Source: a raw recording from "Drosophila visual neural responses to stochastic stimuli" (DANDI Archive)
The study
The authors image neurons of the motion-detection circuit in the optic lobe of living fruit flies by two-photon microscopy while the flies view visual stimuli. They alter ion channel expression in single cell types to ask how the timing of excitatory and inhibitory inputs sets the speed tuning of the direction-selective T4 and T5 cells.

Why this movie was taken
It is one of many recordings of Mi1 neurons, excitatory medulla inputs to T4. This one is from a female control fly with no manipulation listed (label Mi1_ArcLD); another file in the set comes from a fly expressing the sodium channel NaChBac in Mi1. Mi1 carries the voltage indicator ArcLight, which dims slightly on depolarisation. One grey panel shows fluorescence (excitation 930 nm). The clip is an excerpt, raw frames 1863-2642 of 8497, with 4 averaged per frame: 195 frames over 59.69 s, about 0.31 s apart, assuming the stated 13 Hz (a header says 3 Hz, taken to be an error). Frames appear already motion-corrected, which can leave black margins and jumps; 1 px smoothing, fixed contrast, no bleaching correction. Stimulus type and times in this clip are not stored; horizontal stripes or uniform flicker are probably stray stimulus light. Voltage signals may be too small to see. The scale is not recorded, and the picture may be rotated or mirrored.

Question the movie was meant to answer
Does ArcLight fluorescence in the Mi1 neurons of a control fly change over time during a visual stimulation session, and if so, where and how?

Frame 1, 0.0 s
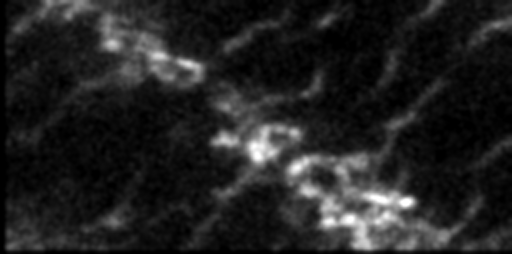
Mi1 neurons carry brightness information through the fly's medulla, one per column, and this frame shows parts of several. From other work, light increments hyperpolarise the lamina cell L1, which then releases less glutamate. This relieves inhibition on Mi1, which depolarises in a graded way and releases acetylcholine onto T4 dendrites in layer M10. The timing of that excitation relative to other inputs helps set T4's speed tuning. This control fly provides the unmanipulated Mi1 response.

ArcLight sits in the membrane and dims on depolarisation, so an ON response should appear as a small loss of fluorescence. The Mi1 arbors are brightest where branches pack membrane together: knots and loops form a diagonal band across the columns, probably one medulla layer. Thin neurites run roughly crosswise on both sides, as expected of axons linking layers. Because they continue past the band, M5 is a plausible guess, but other layers remain possible. The dark loop centres probably hold unlabelled processes of other neurons.

The arbors look intact and well labelled, but one frame cannot reveal their voltage: differences between them may reflect expression, membrane density or focus. Only dimming or brightening over time would be informative, and 0.31 s averaging will blunt fast responses.

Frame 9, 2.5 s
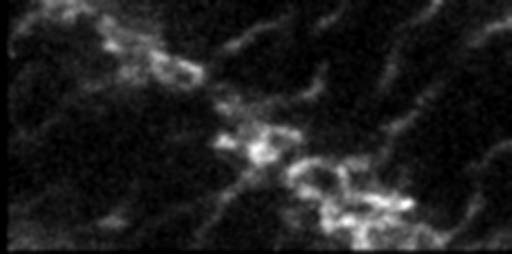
The Mi1 neurons already change brightness together in these 2.5 s, although nothing yet ties this to voltage. The arbors keep their loops and knots, but their ArcLight signal falls by about a tenth within 0.6 s and is back by 1.2 s. Upper arbors, central knot, loops, mesh and axons all take part, so this is a shared dip, with no sign of dimming that passes from column to column as it might with a moving edge.

A brief full-field light increment could depolarise all columns and dim ArcLight in this way. A change in excitation or detection would look the same, and the stimulus is not recorded, so the cause stays open. Some thin axons change more: by 2.5 s one beside the upper arbors has become faint, while the one leaving the central knot remains clear. Such thin processes, barely filling the focal plane, probably fade through slight tissue movement.

The shared change is too large to be photon noise. Deciding whether it is a graded Mi1 response would require the trace to be aligned to the stimulus.

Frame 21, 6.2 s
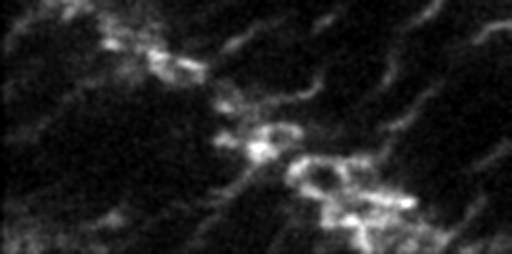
The brain shifts abruptly just before 6.2 s, so the plane now cuts the Mi1 arbors at a slightly different depth. Before that, the arbors' outlines held but their brightness did not: all of them were dim at 4.0 s and about a sixth brighter by 4.9 s, axons included. With little change of outline this is not a depth effect; a shared voltage change or a change in excitation would both fit.

The shift itself is different, because structures are redrawn. The loop below the central knot becomes a more complete ring, the smaller loop beside the knot opens, and the neurite below the knot gains a faint side branch. One axon at the edge sharpens while others lose part of their length. Voltage cannot explain this: depolarisation would dim membrane in place, but would neither redraw loops nor reveal a branch within a fraction of a second. Growth is also far too slow. The fly probably moved, perhaps through its legs, proboscis or muscles in the head, and in-plane registration cannot undo a depth change. Brightness differences across this step therefore cannot be read as Mi1 responses.

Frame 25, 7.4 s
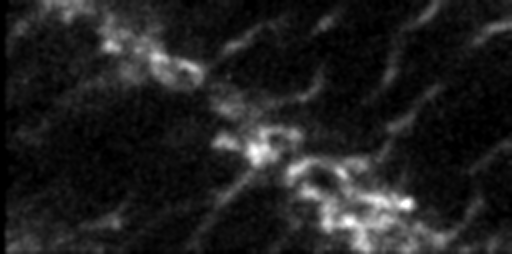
The Mi1 tissue is still settling after the jump, and no voltage response can be separated from this movement. At 6.5 s the axon below the central knot blurs, probably because the brain moved within the averaging window. By 6.8 s it is sharp again as a single process, and the faint side branch seen at 6.2 s has nearly gone. The large loop then opens: by 7.4 s its upper membrane forms an arch separated from the lower piece, while an axon near its far side can be followed closer to the arbors.

Losing the branch and the closed ring reverses two changes of the jump, so the plane has probably drifted partway back toward its earlier depth, as expected if elastic tissue recoils after a brief fly movement. The small arbor above the knot also loses its bright spot, but it turns diffuse as it fades. Defocus therefore explains this better than depolarisation, although a small ArcLight change underneath cannot be excluded.

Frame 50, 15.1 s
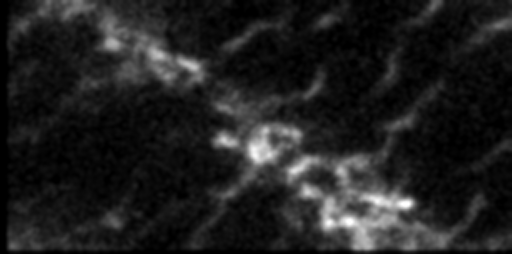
The Mi1 neurons keep their outlines over these 7.7 s, but their brightness rises and falls together. The clearest event is at 8.6 s, when every arbor and axon dims by roughly a tenth and recovers within one 0.31 s step; by 11.7 s the arbors are some 9% above their average. Separate arbors share these changes, so they are not independent noise. A shared depolarisation to a brief full-field light increment would dim ArcLight this way, and so would a momentary drop in excitation or detection, so the cause is open.

The tissue has largely settled, but small movements continue. The membrane arch of the large loop thins at its top by about 9.8 s and stays interrupted, leaving two brighter pieces. The small loop beside the central knot looks hazy at 8.6 s, partly because everything dims then; it is a cleaner ring at 13.8 s and ragged again by 15.1 s. Neighbouring membrane keeps its brightness while these later outlines change, which fits slight shifts in depth, probably from the fly's muscles or pulsing haemolymph. The plane has not returned to the closed ring of 6.2 s, so the partial drift back described earlier still fits.

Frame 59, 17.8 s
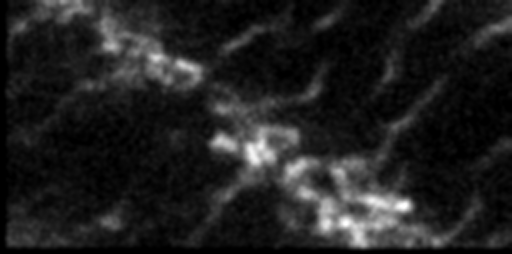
The Mi1 arbors and axons brighten together again, by about a tenth or more from 15.4 to 16.0 s, and then fade back; the tissue also shifts by small amounts. The rise spans upper arbors, knot, loops and mesh, so it is shared, but whether it reflects a common fall in Mi1 depolarisation or a change in excitation cannot be told here.

Some outlines change as well. At 16.0 and 16.6 s the neurite below the central knot is kinked, the knot-facing side of the large loop fills in, and a faint process beside the upper arbors shows more clearly, which the brightening alone may partly explain. By 16.9–17.2 s the neurite is straighter and the loop's side gap reopens. Changes of outline in separate places suggest slight movement through the focal plane, perhaps with muscle activity or haemolymph pumping, although these few frames cannot establish a rhythm.

At 17.8 s the brain starts to slip sideways. The small loop looks flatter and the knot brightens and changes shape, but the small loop's total signal does not fall, so no local depolarisation needs to be invoked.

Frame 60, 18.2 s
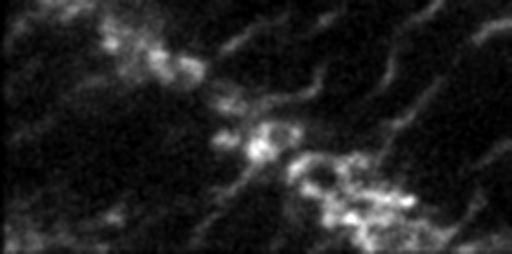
The brain makes another quick movement, and the focal plane now cuts the Mi1 arbors differently; no voltage response can be separated from it. Within one 0.31 s step, the membrane of the large loop below the central knot joins into a nearly continuous ring and the small loop beside the knot opens around a dark centre. The arbor farther along shows more of its mesh, while the upper arbors lose their elongated loop and turn hazier. The faint process beside them fades, yet an axon on the opposite side can be followed farther. The motion-correction margins also change, so the tissue probably moved sideways as well as in depth.

Gains and losses of outline in different arbors fit a shift or tilt of the tissue better than depolarisation, which would dim membrane in place. The closed ring and open small loop recall 6.2 s, so the plane may have moved back toward that depth, perhaps through another brief muscle contraction.

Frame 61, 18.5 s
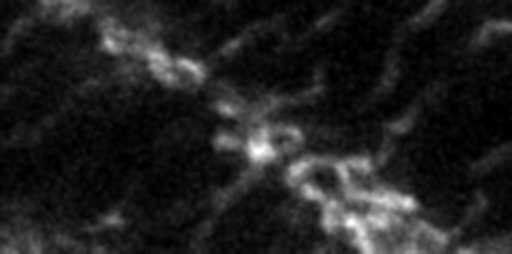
The Mi1 tissue keeps moving away from its earlier plane after the jump at 18.2 s, and this again masks any voltage response. The upper arbors regain a bright strand, but the picture as a whole resembles the frames before the jump even less than at 18.2 s. The large loop below the central knot does not reopen: its dark centre stays enclosed, and its far side now appears as a straighter strut. The movement is therefore still under way rather than already rebounding; a sustained pull by muscle or haemolymph pressure is a possible cause.

The arbors and several axons dim by a few percent together, which at first sight resembles a shared ON depolarisation. However, the axon below the knot and the one near the large loop's far side also widen and blur. Movement within the averaging window, or defocus, can explain this mixture, although a voltage change underneath cannot be excluded.

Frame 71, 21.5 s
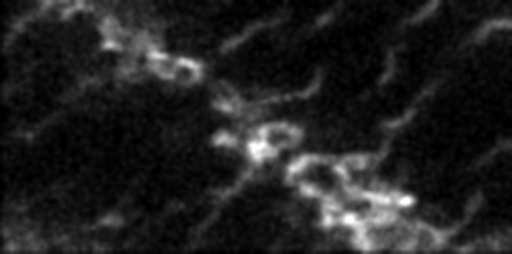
The Mi1 tissue first moves still further from its earlier plane, reaching its farthest about 19.1 s, and then works back over the next two seconds. At 18.8–19.1 s the knot, loops and mesh are about a tenth below their average and the axon below the knot is fainter still, while the axon near the large loop's far side keeps its brightness. A shared depolarisation should have dimmed both axons, so a tilt or depth shift is the better explanation for this dip. By 19.4 s the arbors have largely recovered and both axons are narrow and distinct.

The large loop keeps its enclosed dark centre throughout, so the plane does not simply return to where it was. Small shifts continue: axons soften at 20.0 s, and at 21.5 s another quick slip makes them crisp, opens the end of the upper arbors into a rounder loop and shows a gap in the mesh beyond the large loop. By then the tissue again looks much more like it did before the jump, though not identical.

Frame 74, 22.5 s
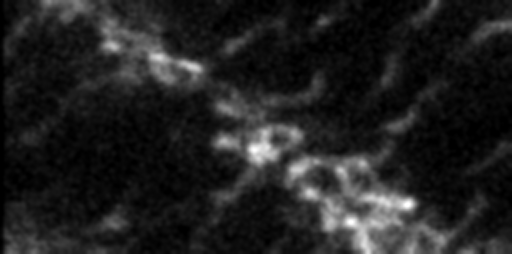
The Mi1 tissue shifts only slightly over this second, but enough to change which membrane lies in focus, and the arbors' brightness stays within a few percent. By 21.8 s the rounder loop at the end of the upper arbors has already flattened. A second dark centre then emerges beside the large loop, and by 22.5 s Mi1 membrane rings it, with the strut at the large loop's far side now a wall shared by two loops. This is probably a neighbouring part of the same arbor tilting into focus around other neurons' unlabelled processes, since new branches could not grow this fast.

The axons below the central knot and near the large loop widen and lose stretches of their length by 22.5 s. Shared depolarisation would dim them without broadening them, and the knot stays bright, so defocus or motion remains the better explanation. A change of a few percent could still be hidden underneath.

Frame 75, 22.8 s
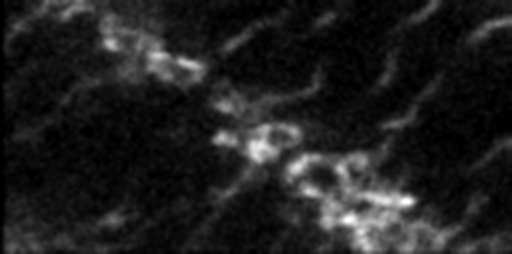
The Mi1 arbors dim together by several percent within one 0.31 s step, while the tissue slips slightly and the axons come back into focus. The knot loses about a tenth and the upper arbors almost as much; the loops and mesh lose a few percent. A shared ON depolarisation would dim ArcLight like this, but the simultaneous slip, or a drop in excitation, leaves the cause open.

The axon below the central knot narrows and can be followed farther from the band, and the one near the large loop's far side becomes a thin, bent line. They sharpen without brightening, so this looks like an end to defocus or to movement within the averaging window, as suggested at 22.5 s.

The second loop partly closes as its dark centre shrinks and its outer wall breaks up, while the neighbouring large loop keeps a clear centre and the small loop beside the knot stays ringed. One loop losing its outline among intact neighbours suggests that a slight tilt or depth shift has taken it partly out of the plane.

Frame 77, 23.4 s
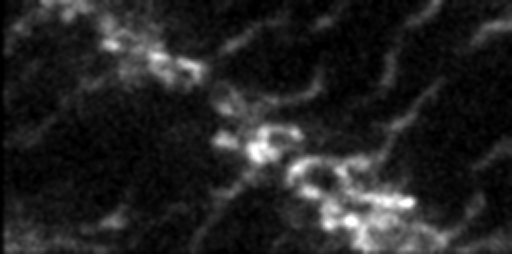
The Mi1 arbors brighten together by about a fifth within 0.6 s, reaching the brightest moment so far. Upper arbors, knot, small and large loops, mesh and axons all rise, while the outlines change little, so a depth shift is not enough to explain it. Repolarisation from the dim state at 22.8 s would brighten ArcLight in every column, as a full-field light decrement might cause. A rise in excitation or detection would do the same, and 20% would be a large voltage signal, so I leave the cause open.

The axon near the large loop's far side, bent at 22.8 s, straightens at 23.1 s, and by 23.4 s it runs as a nearly continuous line to the upper strand of the second loop. That strand may be where this axon joins its arbor, although nearness in one plane does not prove they belong to the same cell. Its greater length comes partly from the general brightening. The second loop's outer wall fades and the small loop loses part of its lower wall against this rising background, so these losses do suggest a slight tilt or depth shift.

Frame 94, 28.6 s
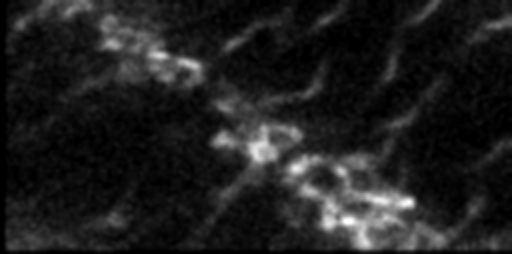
The Mi1 arbors drop back from the bright peak at 23.4 s by more than a tenth within a second, and then keep rising and falling together over these 5.2 s. The tissue moves only slightly meanwhile, with no jump like the one at 18.2 s: the knot, the small loop and the large loop's dark centre persist throughout. Shared brightness changes without a change of plane cannot be put down to movement; common Mi1 voltage or a change in excitation remain possible.

At 27.7 s the axon near the large loop's far side runs into the upper strand of the second loop with almost no gap. This strengthens the guess that it joins that arbor, though one plane still cannot prove it. The arbors are bright at 28.3 s and about a tenth dimmer one step later. By then, at 28.6 s, the junction is hazier and the far stretch of the axon below the knot has faded, as a general dimming would produce. Faint membrane partly enclosing the second loop's centre does not fit dimming alone, so a small depth shift or tilt probably contributes.

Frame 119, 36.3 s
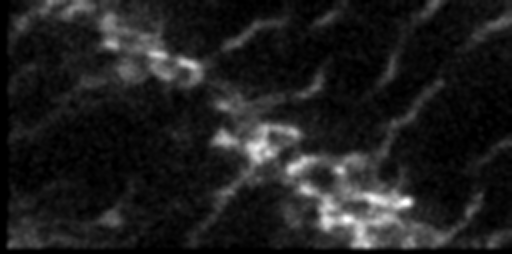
The Mi1 tissue stays unusually still for these 7.7 s, yet the arbors dip together, which makes this the best stretch for seeing shared brightness changes. They are about 9% above average at 29.2 and 30.8 s, fall by more than a tenth by 31.7 s and stay roughly 5% low until about 33 s before recovering. Upper and lower arbors follow the same course. A shared Mi1 depolarisation could do this, but so could slow changes in excitation or detection, and no stimulus record is available to decide.

A slow, uneven shift remains on top. The wall between the large and second loops is nearly whole at 29.8 s, shrinks to a spot by 33.8 s, lengthens slightly at 35.1 s and is a spot again at 36.3 s. The axons near the large loop's far side and below the knot are by then narrow and traceable for longer. Axons gaining length while a loop wall is lost suggest a slight tilt or depth shift, since voltage should not redraw outlines.

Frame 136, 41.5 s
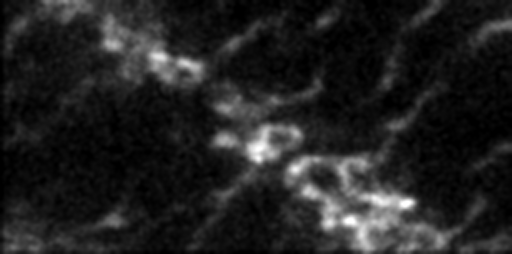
The calm stretch ends as the Mi1 tissue jerks and then slides to another depth, and the arbors again dim and brighten together. Motion-correction margins grow around 38–39.7 s, with a blurred frame at 39.1 s, and vanish by 41.5 s, so the brain moves sideways first one way and then the other. All the arbors and axons are several percent dim at 39.4 and 40.0–40.3 s and bright again by 41.2 s. The outlines around 40 s are close to those at 36.3 s, so depth alone does not explain this dip; voltage or excitation could.

The wall between the large and second loops, only a spot at 36.3 s, grows downward at 38.2–38.8 s and spans most of the gap by 39.7 s. By 41.5 s the large loop also gains a continuous roof, and the small loop closes around its dark centre. The axon near the large loop's far side breaks up at 38.8 s, partly recovers at 39.7 s, then ends patchy, while the one below the knot becomes fainter. Arbor membrane appearing where there was little shows that the plane has tilted or shifted by 41.5 s.

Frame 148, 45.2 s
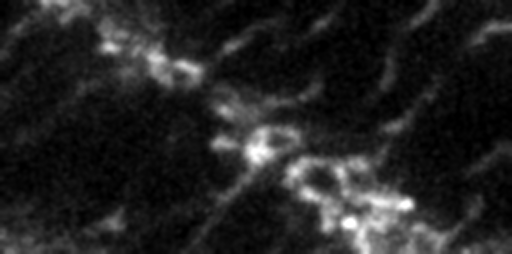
The Mi1 tissue does not rest at the depth of 41.5 s but slides further, departing most from its earlier plane at about 42.8 s and then returning only partway by 45.2 s. Brightness changes in opposite directions during this slide: at 42.8–43.4 s the knot dims by about a tenth and the axon below it by more, while the axon near the large loop's far side and the hooked process above the knot are brighter than average. Shared depolarisation could not do both, so this part is tilt or depth.

From 44.6 to 45.2 s, however, all the arbors and axons brighten together, the arbors by about a fifth. A bright spot in the mesh beyond the large loop, dim at 44.6 s and recovered by 45.2 s, is part of this general rise and needs no local explanation. Shared voltage, a change in excitation and the end of the slide could each contribute.

The roof of the large loop and its wall with the second loop persist. The axon below the knot looks broken and kinked at 42.2–42.8 s, then straightens and is continuous by 45.2 s, without any loop losing its wall; the axon-for-wall trade-off is therefore not a fixed rule.

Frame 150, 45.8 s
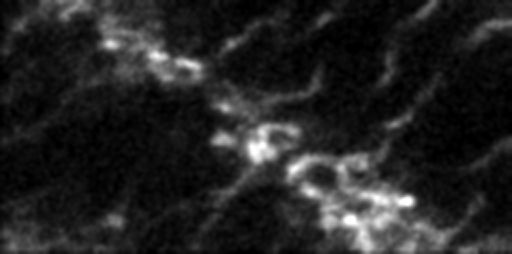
The Mi1 tissue makes another quick, small movement, while the arbors stay near their brightest level of the clip, about 7–10% above average. At 45.5 s the axon below the knot dims slightly and the one near the large loop's far side turns patchy, although its total signal hardly changes. By 45.8 s the latter is crisp again, a hooked process above the knot brightens and can be followed to its tip, and a faint neurite on the opposite side of the band becomes traceable.

A shared ON depolarisation would have dimmed the arbors along with the axons, and they stay bright, so nothing here calls for one. The arbors are redrawn at the same time: the large loop keeps its roof but opens on the side facing the knot, the second loop's dark centre shrinks, and the mesh beyond shows clearer gaps. Movement during averaging followed by a slightly different depth explains both.

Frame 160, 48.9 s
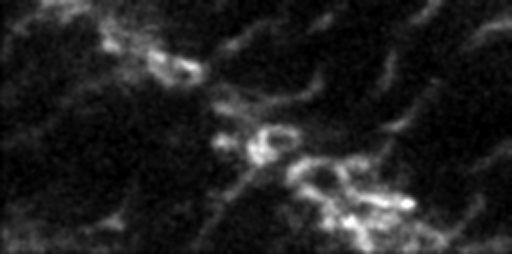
The Mi1 tissue moves slightly back and forth over these 3.1 s, and the arbors share less of their brightness change than in most stretches. Their average slips from about 8% above normal to near normal and no column stands apart. The knot, the large loop's dark centre and its roof persist. The second loop's centre is clearly ringed at 46.8 s, fills in along its upper strand at 47.4 s and is partly enclosed again by 48.9 s. The axon near the large loop's far side is a long line at 47.4 s, blurs at 48.3 s and ends patchy.

At 48.9 s the knot is slightly duller than at 45.8 s, but the axons below the knot and near the large loop are not dimmer than in the preceding frames, so there is no shared dip at this moment. The small loop's lower wall becomes more complete, the end of the upper arbors opens into a rounder loop, and a thin strand appears between those arbors and the hooked process. Membrane appearing there as an axon turns patchy fits a small depth shift or tilt, probably driven by muscle or haemolymph movement.

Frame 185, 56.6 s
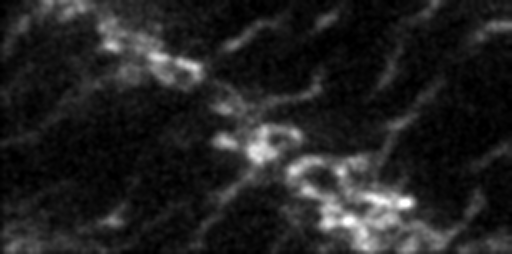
The Mi1 arbors and axons again brighten and dim together while their tissue shifts slightly back and forth. They are several percent low at 50.2 s, rise by about a tenth at 50.8 s, fall to roughly 8% below average at 52.0 s and are near or slightly above average at 56.6 s, with no jump of outline to match. A common voltage change would look like this, as would a change in excitation, so these swings cannot yet be assigned.

At 50.2 s and again at 55.4 s the axons below the knot and near the large loop's far side widen or break up; at 52.9–54.2 s and at 56.6 s they are narrow and traceable. The dip at 50.2 s probably adds to their fading, but widening points to movement as well.

The wall between the large and second loops is long at 50.2 and 55.4 s, shorter at 52.9 s and little more than a spot at 56.6 s, when the small loop's lower wall also thins. Such redrawing favours tilt or depth shift over voltage. At 56.6 s the axon near the large loop appears to run past the end of the second loop's upper strand, so my guess that they join there is now less secure.

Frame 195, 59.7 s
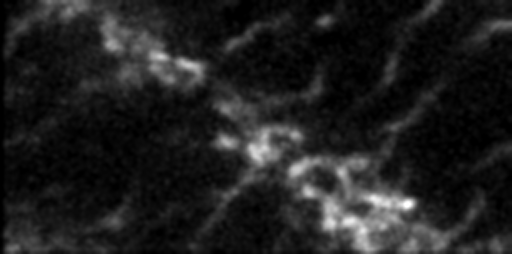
The Mi1 arbors and axons dim together from about 57.2 s and stay roughly 8% below their preceding level until the clip ends. Most of the labelled membrane takes part, and the outlines before and after match as well as frames from one calm stretch match each other, so a change of plane is not a good explanation. A sustained shared depolarisation would look like this; lower excitation or detection would too, and 2.5 s is too short to tell whether it would recover.

The brain also jerks briefly at about 58.2 s. The axons widen and the knot and mesh smear, then everything is sharp again by 58.8 s, still dim, so the jerk does not cause the dimming. By 59.7 s the tissue has shifted slightly again: the large loop opens on its lower, knot-facing side while its wall with the second loop lengthens, and the hooked process loses its base but keeps its tip. The axon below the knot stays narrow and continuous despite the longer wall, so the axon-for-wall trade-off fails here too.

Over the minute, Mi1 fluorescence changes in two ways: outlines are redrawn when tissue moves, and brightness rises and falls across all columns together. Only stimulus-aligned traces could say how much of the second is voltage.

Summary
Mi1 neurons carry brightness-increment signals through the columns of the fly medulla. From other work, light relieves glutamatergic inhibition by L1, with GABAergic inhibition also contributing to ON responses [PMC6845231]; Mi1 depolarises and excites T4. Membrane ArcLight should then dim.

Here the Mi1 arbors form a band of knots and loops, probably one medulla layer, with axons crossing on both sides. Two kinds of change overlap. First, all arbors and most axons brighten and dim together, with a standard deviation of about 4% and swings of 10–20% within a second (0.0–1.2, 4.0–4.9, 8.6, 22.8–23.4, 50.8–52.0 s). They are several percent low at about 31.7–33 s and again from 57.2 s to the end. Second, the tissue moves. The brain jumped just before 6.2 s and at 18.2 s, slid to another depth from 41.5 s and jerked at 58.2 s. After 18.2 s it moved further until about 19.1 s before returning; after 41.5 s it was farthest at about 42.8 s. Loops closed or opened far faster than neurites could grow. By 59.7 s the main knots and loops remained recognisable.

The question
Fluorescence does change over time, and not only where tissue moves. Separate arbors rise and fall together, mostly without redrawn outlines: compare 22.8 with 23.4 s, or the dimming after 57.2 s. Pooled over the arbors, random noise is only about 0.4%, so these swings are real signals, and they are largely unrelated to sharpness or displacement. Their cause is unresolved. A full-field stimulus could drive all Mi1 columns together, but a change in excitation or detection would also scale all labelled membrane alike. The dim spaces between neurites rise and fall roughly in proportion, which hints at the latter, though out-of-focus Mi1 light and an unknown dark level leave this open. Another recording from this fly has similar shared swings; three control recordings from other subjects and the NaChBac recording have weaker ones (about 1.5–3%). No wave from column to column was seen. Other changes are movement: at 18.8–19.1 and 42.8–43.4 s some parts dimmed while others kept or gained brightness. Without stimulus times, none of this can be called a visual response.

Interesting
1. Several loops keep dark centres despite movement (0.0, 22.8, 41.5, 59.7 s). Mi1 membrane may wrap other neurons' processes, or the centres may be Mi1's own cytoplasm outlined by a membrane label. That they are real structures is fairly certain; their identity is not. A cytosolic marker in Mi1, labelled L1, or electron microscopy would decide.

2. The whole network brightens and dims as one. I am confident of the shared swings but unsure of their cause. A voltage-insensitive red membrane marker, recorded with the stimulus trace and laser power, would decide: voltage would change ArcLight alone, and excitation would change both.

3. Jumps are followed by partial return (6.2–7.4, 18.2–21.5 and 41.5–45.2 s), slowly in the last two, suggesting elastic tissue pulled by muscle or haemolymph. I am confident of movement but unsure of its cause. Filming the legs and proboscis would test it.

4. Axons sometimes gain length as loop walls vanish (23.4, 36.3, 56.6 s), but not at 45.2 or 59.7 s. Arbor and axons may lie at slightly different depths, but axon brightness also follows the shared swings, notably at 23.4 s, so confidence is low. Fast volume imaging would test it.

